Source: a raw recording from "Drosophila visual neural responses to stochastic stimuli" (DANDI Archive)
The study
The authors manipulate ion channel expression or synaptic output in single cell types of the fly motion-detection circuit, and ask how the timing of excitatory and inhibitory inputs relates to the speed tuning of the direction-selective T4 (light edges) and T5 (dark edges) neurons.

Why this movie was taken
It is one of many recordings, not chosen for what it shows, and may be uneventful. By its label (T4T5_GC6f_TNT) it is a genetic control: tetanus toxin transgene with no target cell type. A living female Drosophila's optic lobe is imaged by two-photon microscopy (930 nm); T4 and T5 carry GCaMP6f, brighter when calcium rises. Left: fluorescence, fixed contrast. Right: dF/F against each pixel's 25th percentile, from -91.5% (black) to +255.3% (white). The session used visual stimuli, but those shown in this clip are not stored; horizontal stripes or uniform flicker are probably stray stimulus light. The clip covers 0 to 59.69 s, the first 780 of 12762 raw frames, 4 averaged per frame, assuming 13 Hz (a series header says 3 Hz, taken as an error). Frames appear already motion-corrected, so black margins and jumps can occur; 36 raw frames were moved back. Bleaching is uncorrected. Scale not recorded; orientation may be rotated or mirrored.

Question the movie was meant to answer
In this control fly, does T4/T5 fluorescence change during the session, and if so where and when?

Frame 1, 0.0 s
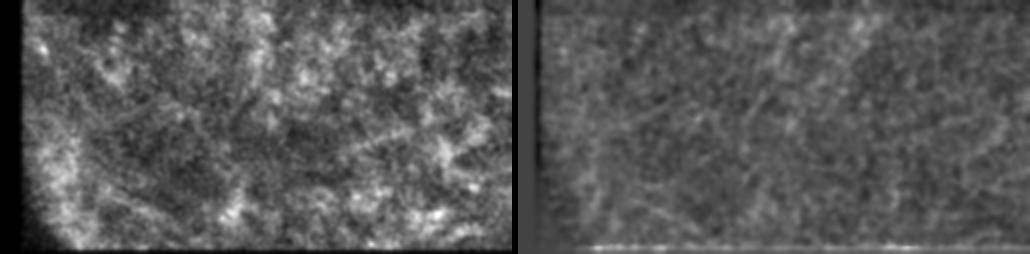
T4 and T5 neurons are the first direction-selective cells in the fly's motion pathway, and their calcium is what GCaMP6f reports here. From other work, T4 dendrites in medulla layer 10 collect input about light edges, and T5 dendrites in lobula layer 1 about dark edges. Each cell combines excitatory and inhibitory inputs from neighbouring points in visual space with different delays, so motion in its preferred direction depolarises it and opens calcium channels. The axons of both types sort by preferred direction into four retinotopic lobula plate layers (PMC5582866). The study alters the input cells to ask how this timing sets speed tuning. In this control, tetanus toxin should not be expressed, so the input cells should release transmitter normally.

The neuropil shows dense clumps of labelled processes, probably dendritic or axonal arbors, joined by a few thin neurites and separated by dimmer gaps. I cannot assign the layers from this frame. No arbor stands out in dF/F, but the whole neuropil sits about 23% above its baseline for the clip, so the population may already be slightly active rather than at rest. Clumps bright in raw fluorescence are hardly raised above the rest, so their extra brightness mostly reflects indicator amount and process density. Faint neurite outlines in dF/F may be slight tissue displacement, and the bright lower border is a registration edge.

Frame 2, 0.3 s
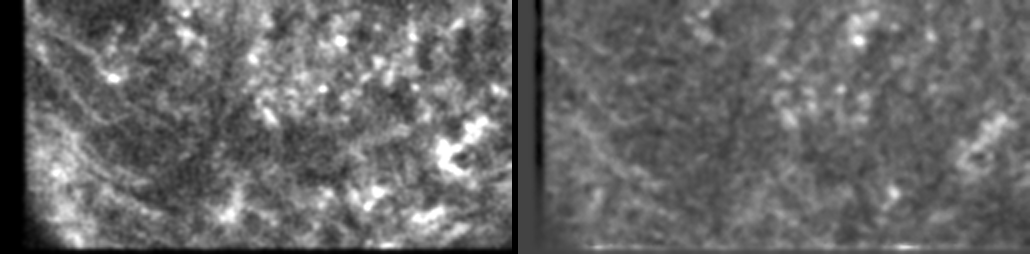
T4/T5 processes across much of the neuropil take in calcium over this third of a second. Median dF/F roughly doubles, from about 23 to 44%, while two sets of processes rise well above it. One is a pair of neighbouring clumps at one edge of the labelled neuropil, which now appear joined. The other is a broad patch of small puncta, probably synaptic boutons, whose brightest members reach dF/F as high as the clumps. A rise in so many processes fits a drive that reaches many retinotopic neighbours at once, on top of stronger local depolarisation, and GCaMP6f is fast enough to report it within 0.3 s. A change of scene as the session begins could do this, although in other work T4 and T5 hardly respond to full-field flashes (PMC13211874), so plain brightening would be a weak drive. The stimulus is not stored.

Part of the change is probably not calcium. Thin neurites now run as different arcs and some earlier ones are gone, which suggests that the tissue moved in depth. A plane shift could sharpen the puncta, so persistence over the next frames would test both signals.

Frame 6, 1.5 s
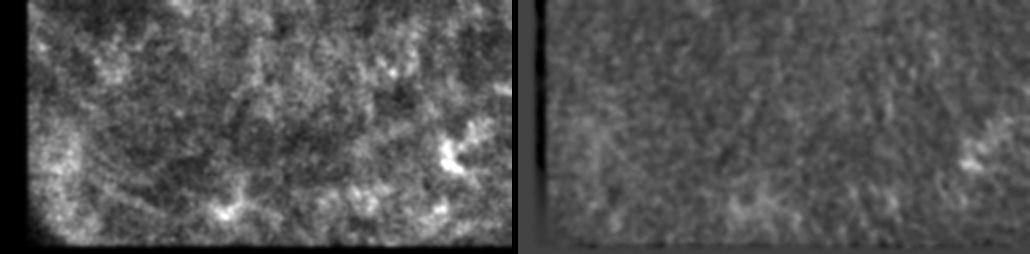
The T4/T5 population starts to clear a calcium rise that was both widespread and locally strong. In the paired clumps, dF/F climbs to a high level by 0.6 s, stays there to 0.9 s, and has fallen to about a third of its peak by 1.5 s, with the remnant in one part of the arbor. The same ring and branch light up and dim in place, unlike the neurites, so tissue movement alone is a poor explanation. Calcium entry probably outpaced removal for about half a second, then input ended or inhibition caught up, and pumps and buffers cleared the calcium; the indicator's own decay would lengthen the fall.

The puncta peak at 0.3 s and are back level with their surroundings by 0.9 s, while the clumps are still at their peak, so input may pass from one group to the other. A registration edge disappears over the same frames, so plane movement remains plausible for some puncta. The rest of the neuropil falls more slowly, from a median dF/F of about 44 to 20% by 1.5 s, so activation was not confined to these sites. The clumps also remain raised in raw fluorescence, so much of what is left there is still calcium.

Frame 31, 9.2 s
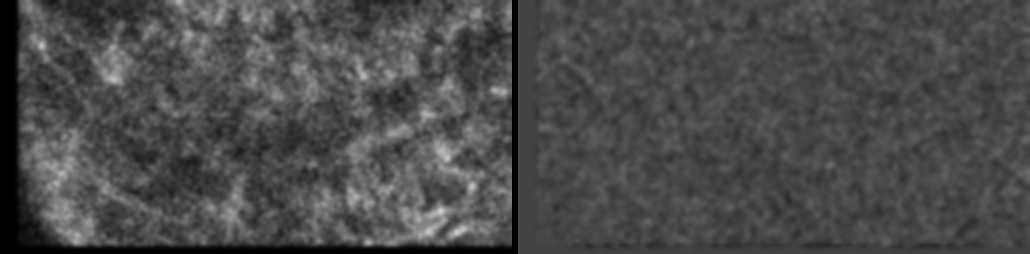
The T4/T5 arbors finish clearing their calcium and settle into rest, with no new arbor transient. In the paired clumps, the remnant dims through 2.8 s, is nearly gone from dF/F by 4.0 s, and then stays low. The whole neuropil declines alongside, from a median dF/F of about 20% at 1.5 s to 7% by 4.6 s. A second arbor, near the lower edge of the neuropil and still raised at 1.5 s, loses its signal by 2.8 s. A small bright spot beside the clumps keeps its brightness, so loss of the focal plane is unlikely to explain the decline.

A tail of one to three seconds outlasts the usual decay of GCaMP6f, so weak input probably continued or the largest loads were extruded slowly; some bleaching could add to the shared decline. A thin neurite on the upper left side stands out in dF/F from 3.4 s to about 7.4 s, waxing and waning. At 4.9 and 7.1 s it bends into a faint row of puncta, as an axon meeting its terminal would. Its brightness does not follow the shifting lower registration margin, so weak calcium entry is as likely as movement, though a change in depth could do the same.

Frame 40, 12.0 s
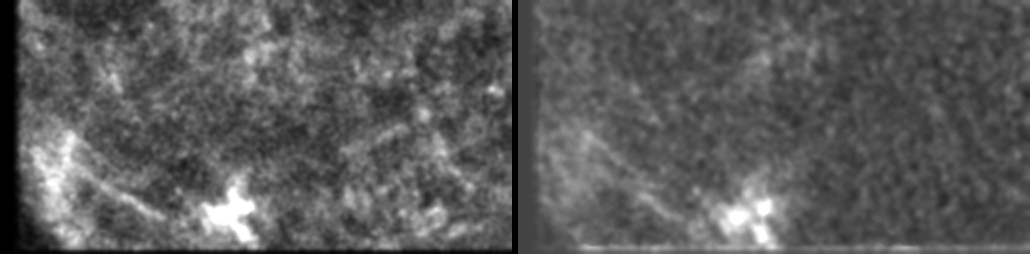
T4/T5 neurons leave rest and activate one local group after another, which fits excitation moving between retinotopic neighbours. A thin neurite on the left side rises first, from 9.8 s, about 1.3 s before any arbor. At 11.1 s a separate neurite and the arbor at its tip brighten together on the upper left side of the neuropil, and that arbor peaks at 11.4 s. By 11.7 s its signal is patchier, while a lower, roughly parallel neurite brightens and the arbor at its end, near the lower edge, begins to rise. By 12.0 s that second arbor is intensely bright in both raw fluorescence and dF/F, the left margin has risen more weakly, and the first arbor has mostly faded.

The steep rise within 0.3 s suggests strong depolarisation and calcium-channel opening. A moving edge would produce this order. The stimulus is not stored, but a second control fly from the same dataset also goes from quiet to an upper-left response and then to the lower edge at 11 to 12 s. That shared timing makes spontaneous input unlikely. Streaky dF/F at 11.7 s suggests tissue movement, which may sharpen the neurites but poorly explains so large a local rise. My earlier movement explanation for neurites was too general: some light up with their arbors, so they probably carry calcium signals.

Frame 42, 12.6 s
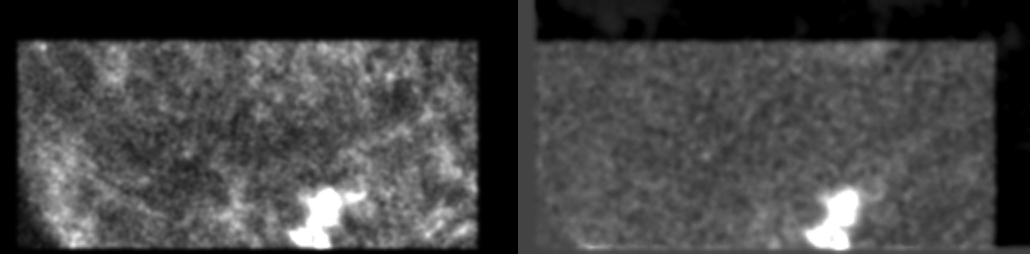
Excitation reaches a further T4/T5 arbor farther along the lower edge of the neuropil while the one that peaked at 12.0 s clears its calcium. At 12.3 s both are active, the first fading and the second showing a ring and branches; by 12.6 s the second saturates the raw and dF/F displays, while the first is nearly back to rest and the left margin has dimmed too. Three sites in sequence strengthen the case for input sweeping across retinotopic neighbours, as a moving edge would produce, though independent inputs remain possible. The first arbor's fall, within about 0.6 s, is near GCaMP6f's own decay, so its input probably ended abruptly, perhaps with inhibition following.

The tissue also jumps, and black margins are missing data, not lowered calcium. Other neurites keep their places and both arbors show at 12.3 s with different shapes, so one displaced arbor is unlikely, although a depth change could alter the amplitudes.

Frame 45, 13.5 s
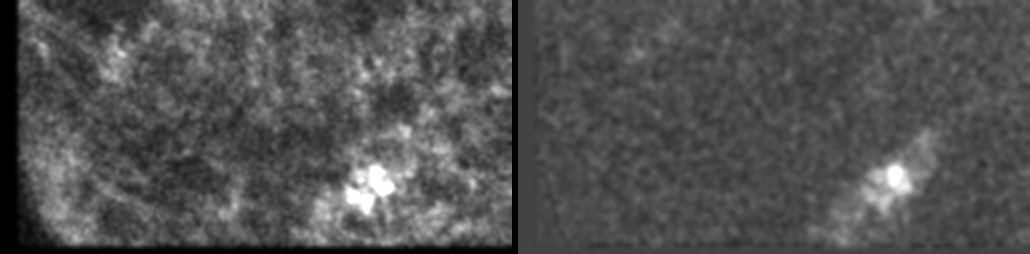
Excitation moves on along a diagonal strip of T4/T5 arbors, with each site clearing its calcium after the next lights up. By 12.9 s the signal reaches from the lower-edge arbor into a neighbour farther up the strip. At 13.2 s the first has faded sharply while the neighbour stays saturated, and a ring and small spot beyond it rise weakly. By 13.5 s one core remains strong and the rest is dim, so input is probably ending along the strip. This ordered rise and fall strengthens the case for a stimulus edge crossing neighbouring receptive fields. The strip may be part of one retinotopic layer, but the layer cannot be identified.

A separate patch of puncta brightens at 12.9 s and is gone by 13.5 s. It appears while the frame offset is steady, which favours calcium, perhaps in synaptic boutons driven by the same stimulus. My earlier preference for plane movement to explain such puncta was probably too strong, though depth motion remains possible.

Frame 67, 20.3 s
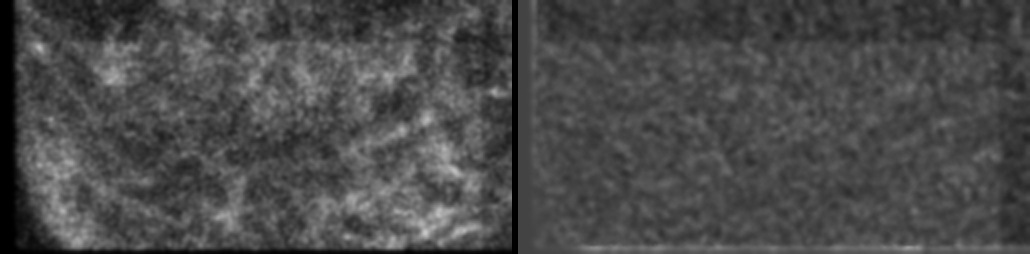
The T4/T5 strip finishes clearing its calcium and the population returns to rest, so the excitation that moved along it has ended. The core still saturated at 13.5 s is only moderately raised at 13.8 s, faint at 14.2 s and indistinguishable from its surroundings by 14.8 s. It leaves no tail like that of the paired clumps, which suggests that input stopped cleanly and that pumps and buffers kept up. Inhibition may have helped, but GCaMP6f reports hyperpolarisation poorly when resting calcium is already low.

No arbor holds a strong transient from 14.5 to 20.3 s. A branch and clump on the right side look brighter in raw fluorescence from 15.7 to 19.1 s, and dF/F there rises weakly, by about 15% above the surroundings, from 16.3 to 17.2 s. That could be slight calcium entry or a small change in depth. The oblique neurite that sharpens by 20.3 s lacks a clear dF/F rise, and probably reflects tissue movement. The dim top and right bands at 20.3 s are registration gaps, not inhibition.

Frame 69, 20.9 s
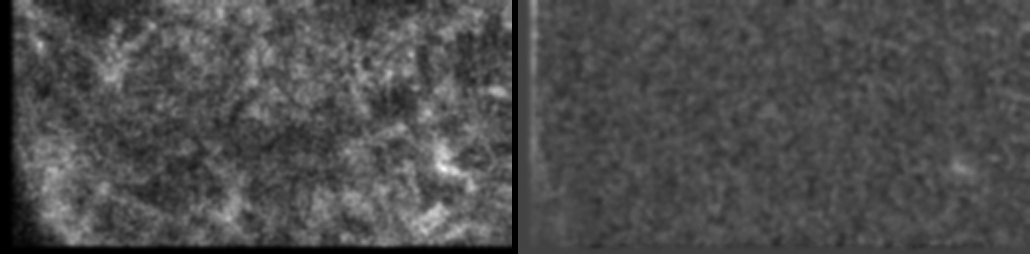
Most T4/T5 neurons stay at rest, but one small group of processes on the right side of the neuropil may be starting to take in calcium. By 20.9 s a compact spot there is modestly raised in dF/F and matches a brighter core in raw fluorescence, while the surrounding arbors stay flat. That would fit weak, local depolarisation opening a few calcium channels, far short of the saturating responses at 12 to 13 s. A brighter patch lies near this site at 20.6 s, but it cannot be separated from the texture that tissue movement adds across dF/F in that frame, so the onset is uncertain.

The tissue jumps at 20.6 s and is back by 20.9 s; the black margins are missing data. The oblique neurite has lost some of its sharpness at 20.9 s, which supports movement rather than calcium there. A change in depth could also brighten the new spot, so whether it persists or grows is the test.

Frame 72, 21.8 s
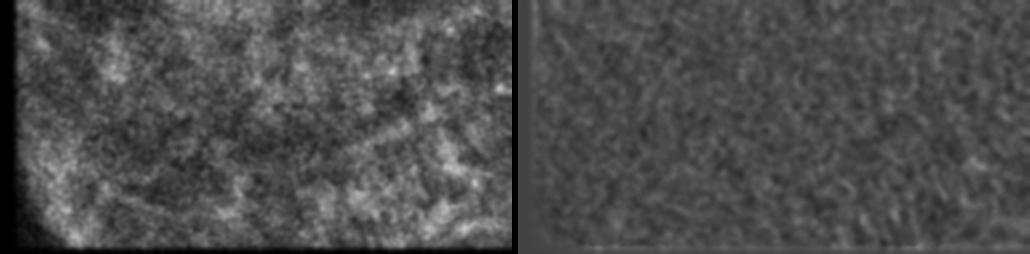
The small group of T4/T5 processes on the right side of the neuropil does not go on to a larger calcium transient. Its dF/F spot is nearly gone by 21.2 s and absent at 21.5 s, while the bright core in raw fluorescence dims and the branch it belongs to stays visible. If calcium entered at 20.9 s, the input was brief and weak, and a fall within about 0.3 s is plausible for so small a load with GCaMP6f. A momentary depth change would look much the same, so I weaken my suggestion that activation was starting there.

A fainter spot appears slightly farther along the same branch at 21.8 s, but streaks across the nearby dF/F suggest tissue movement, so it is not convincing as renewed calcium entry. The other arbors stay near rest. The oblique neurite remains visible without a clear dF/F rise, so it probably shows baseline indicator.

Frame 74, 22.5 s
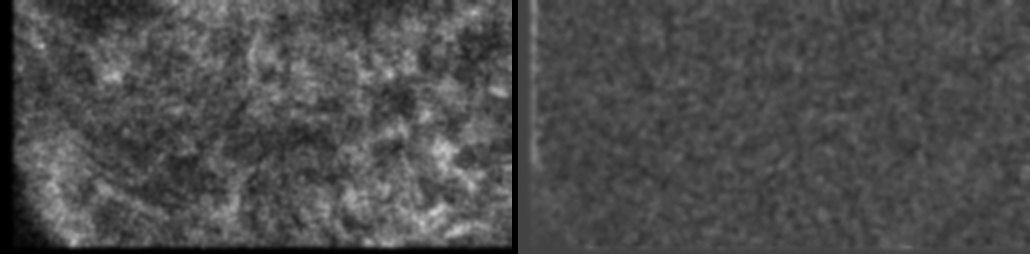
The T4/T5 population stays at rest, with no arbor holding a calcium rise. The faint spot on the right-hand branch at 21.8 s has no counterpart in dF/F by 22.5 s, although the branch's core is still bright in raw fluorescence. That core therefore mostly shows baseline indicator, and renewed calcium entry there is now less likely.

The tissue jumps again at 22.2 s. Streaks and paired light and dark outlines then appear along many neurites at once and vanish by 22.5 s, when the frame is back in place. Widespread edges of this kind fit displacement better than calcium entry, which earlier filled single arbors and left their neighbours flat. A weak response at 22.2 s could be hidden in this texture, but one as large as those at 12 to 13 s would probably show. The fly may be moving its brain slightly, by muscle or body movement, without the imaged T4/T5 processes being strongly driven.

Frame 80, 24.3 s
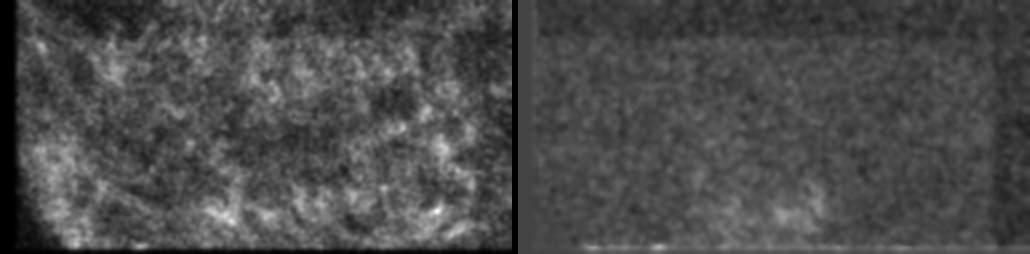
Excitation sweeps across the T4/T5 arbors again, weaker than at 12 to 13 s but along a clearer front. Calcium rises first in the upper-left arbors at 23.4 s. By 23.7 s it is stronger and extends diagonally inward, with a compact process at the top edge lighting up too. By 24.0 s those sites have mostly dimmed while the signal reaches the lower edge, and at 24.3 s only a moderate patch farther along that edge remains. Each group holds its calcium for only about 0.3 to 0.6 s, so input probably passes briefly through successive receptive fields.

The earlier sequence also began at the upper left and reached the lower edge in about 0.9 s, roughly 12 s before. A repeated route and pace favours a recurring moving edge over independent spontaneous inputs, though two passes prove little without the stimulus record. The weaker response could reflect a different stimulus, adaptation or a shifted plane. Displacement texture at 24.0 s and missing margins at 24.3 s do not explain this ordered progression.

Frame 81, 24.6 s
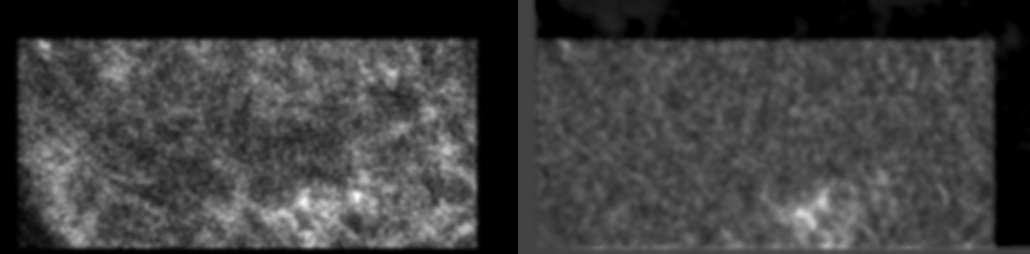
The T4/T5 arbor farther along the lower edge of the neuropil takes in more calcium, so the second sweep is still advancing. Its dF/F climbs from moderate to strong within 0.3 s and fills a compact core with short branches, while the arbor behind it, weakly raised at 24.3 s, falls back toward rest. My last note treated this patch as what remained of the sweep, but it was still rising. A faint rise reaches obliquely beyond the core, perhaps the start of input to the next group along the strip that was active at 12.9 to 13.5 s. This handover between neighbours strengthens the case for a recurring stimulus edge, though the stimulus is still unknown.

The tissue jumps again, and the black margins are missing data. Displacement may change the amplitude and sharpen fine lines elsewhere, but it poorly explains a rise this strong at a site already active before the jump.

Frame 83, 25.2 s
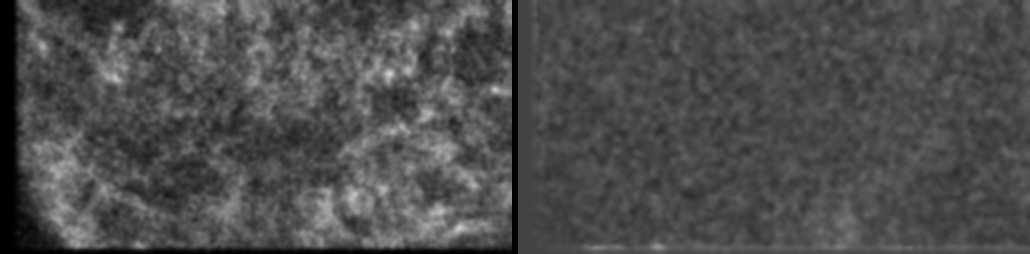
The second sweep makes one more short step through the T4/T5 arbors and then ends. By 24.9 s the group that led at 24.6 s has dimmed, while processes just beside it, farther along the lower edge, rise strongly in both raw fluorescence and dF/F. A bright spot next to them barely shifts, so calcium entering a neighbouring group explains this step better than displacement does. By 25.2 s only a faint haze remains in dF/F, so input has probably stopped there too. A fall this steep within 0.3 s is fast for GCaMP6f, and the tissue jump at 25.2 s may exaggerate it by changing the focal plane.

The oblique strip does not clearly follow. Its puncta at 24.9 s sit among movement-like streaks and are nearly gone by 25.2 s, so I weaken my suggestion that excitation was passing into it. This pass therefore repeats only part of the earlier route, perhaps because the drive was weaker or the strip lay out of focus.

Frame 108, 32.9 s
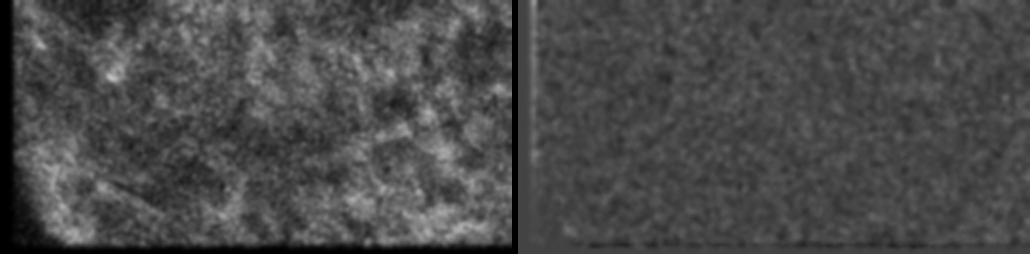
The T4/T5 population returns to rest after the second sweep and stays there, with no strong calcium transient between 25.5 and 32.9 s. The haze left along the lower edge at 25.2 s is gone from dF/F by 26.5 s, so calcium has been cleared and drive there has probably ended. Median dF/F also drifts down across the neuropil, from about 7 to 3%, which could be loss of a weak sustained drive or slow bleaching.

One group of processes on the right side of the neuropil may have been weakly excited. Its branches brighten in raw fluorescence at 26.5 s, its core remains bright at 27.7 s, and a faint dF/F patch accompanies both before fading. Low calcium entry from weak input would fit, but so would a small depth change. Streaks at 28.0 s and paired light and dark lines near the lower right at 28.9 s favour displacement there.

If a stimulus edge recurs about every 12 s, as the two sweeps suggest, this quiet gap is expected and the next sweep should begin near 35 to 36 s.

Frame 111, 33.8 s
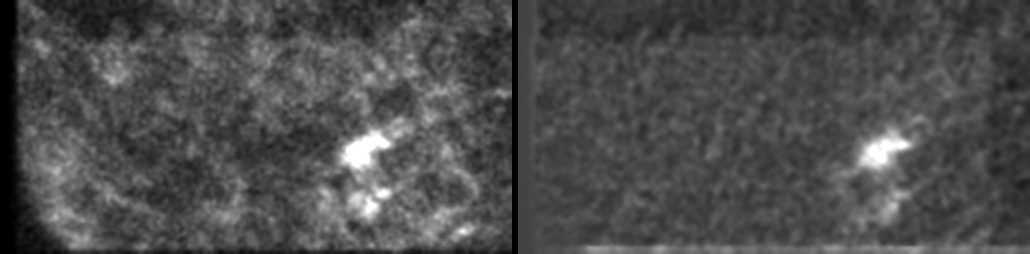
A group of T4/T5 processes on the right side of the neuropil takes in a large calcium load, ending the quiet period. The tissue is flat at 33.2 s. At 33.5 s an oblique branch and a fainter process below it rise slightly in dF/F, and by 33.8 s the branch's inner end saturates both displays while the lower process reaches a moderate level. A weak start followed by a steep rise within 0.3 s fits depolarisation growing until many calcium channels open. The branch's outer part stays only weakly raised, so the peak of excitation may be moving inward, though two samples cannot establish direction.

The frame shifts too, dimming the top and right margins, but displacement poorly explains so large a rise confined to two sites already faintly active.

Both earlier sweeps began at the upper left, whereas this response begins on the opposite side, near where the first sweep ended. That would fit an edge now moving the other way, and the changed starting point could shift its onset by a second or two from my prediction. A second control fly also starts responding on the right side at 33 s, which argues against spontaneous input.

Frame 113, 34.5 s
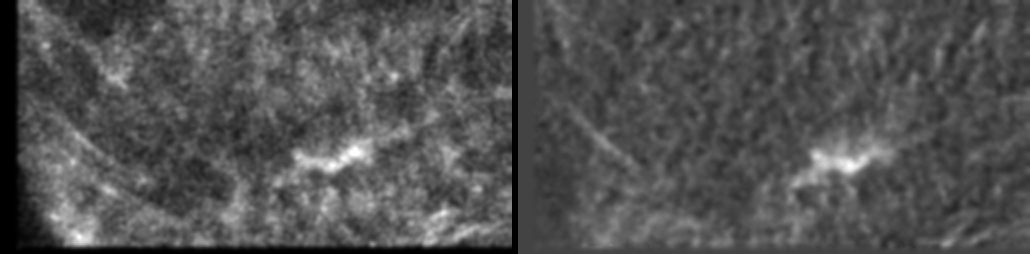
The excited T4/T5 group passes its peak, and activation shifts inward along the branch as its calcium starts to clear. At 34.2 s the core still saturates dF/F, while a process on its inner side and a cluster below that process rise moderately. The lower process active at 33.8 s has lost more than half its signal, and is gone by 34.5 s. By then the core has also dropped and a dimmer, elongated signal reaches farther inward, while a faint haze rises at the lower left. Neighbouring processes probably receive input as the first ones lose it. This strengthens the case for inward progression, as a moving edge would produce, although calcium spreading within one arbor or a depth change could look similar near the core.

The thin neurite on the left side that rose at 9.8 to 12.3 s gains dF/F again at 34.2 s and keeps it at 34.5 s. The frame jumps at 34.2 s and streaks appear at 34.5 s, but the same neurite keeps its place through both, so weak calcium entry is likelier than displacement even though no arbor at its tip lights with it yet.

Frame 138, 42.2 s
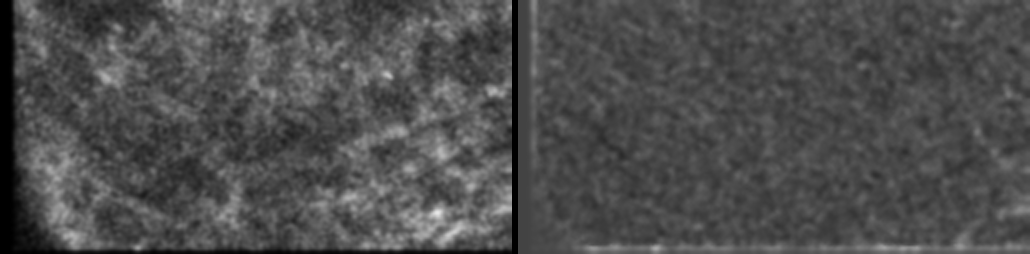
The T4/T5 excitation that began on the right crosses the neuropil to the left before the population returns to rest. At 34.8 s the right-hand branch has nearly cleared, while a compact arbor in the middle of the field and two neurites at the lower left light up strongly. By 35.1 s these dim and a weak signal extends toward the upper left, where thin parallel neurites are the last to fade, by 36.6 s. The centre of activity therefore travels right to left in about two seconds, the reverse of both earlier sweeps and along much the same arc. Shared calcium or a depth change cannot explain separate sites lighting in this order, so an edge moving the other way is the likeliest drive. A second control fly shows the same reversal at 33 to 36 s.

The right-hand core falls from saturation at 34.2 s to its surroundings by about 35 s, with no slow tail like that of the paired clumps at the start, so pumps and buffers kept up with this load. From 37 to 42 s no arbor responds. Processes near the lower right corner stay weakly raised from 37.8 to 40.0 s and faintly at 42.2 s, in thin streaks that could be weak calcium entry or displacement.

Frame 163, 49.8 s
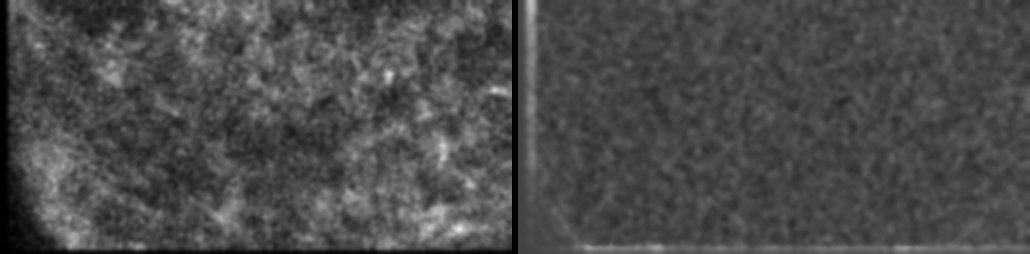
Excitation sweeps across the T4/T5 arbors a fourth time, again from right to left, then ends. At 46.2 s the right-hand branch that responded at 33.8 s and a row of puncta above it take in a little calcium. By 46.8 s the weak signal has moved to a chain of small processes running down to a terminal at the lower edge, and by 47.1 s only haze remains there. At 47.4 s a compact arbor on the left carries a large load, filling a terminal bulb and a looped set of branches. It is half cleared by 47.7 s as processes above it rise, and at 48.0 s an upper-left group is bright before fading at 48.3 s. Each site holds its calcium for about 0.3 to 0.6 s, so input probably passes briefly through successive receptive fields.

The start and end repeat the sweep at 33.5 to 35.4 s and reverse the two before it, as edges moving one way and then the other would do. The right-hand branch responds far less this time, so the drive, the plane or the responding subtype may differ. A second control fly also responds from right to left at 45 to 48 s. A curved process near the lower right corner stays raised from about 47 to 49.5 s, outside this order, as calcium or a depth change could do.

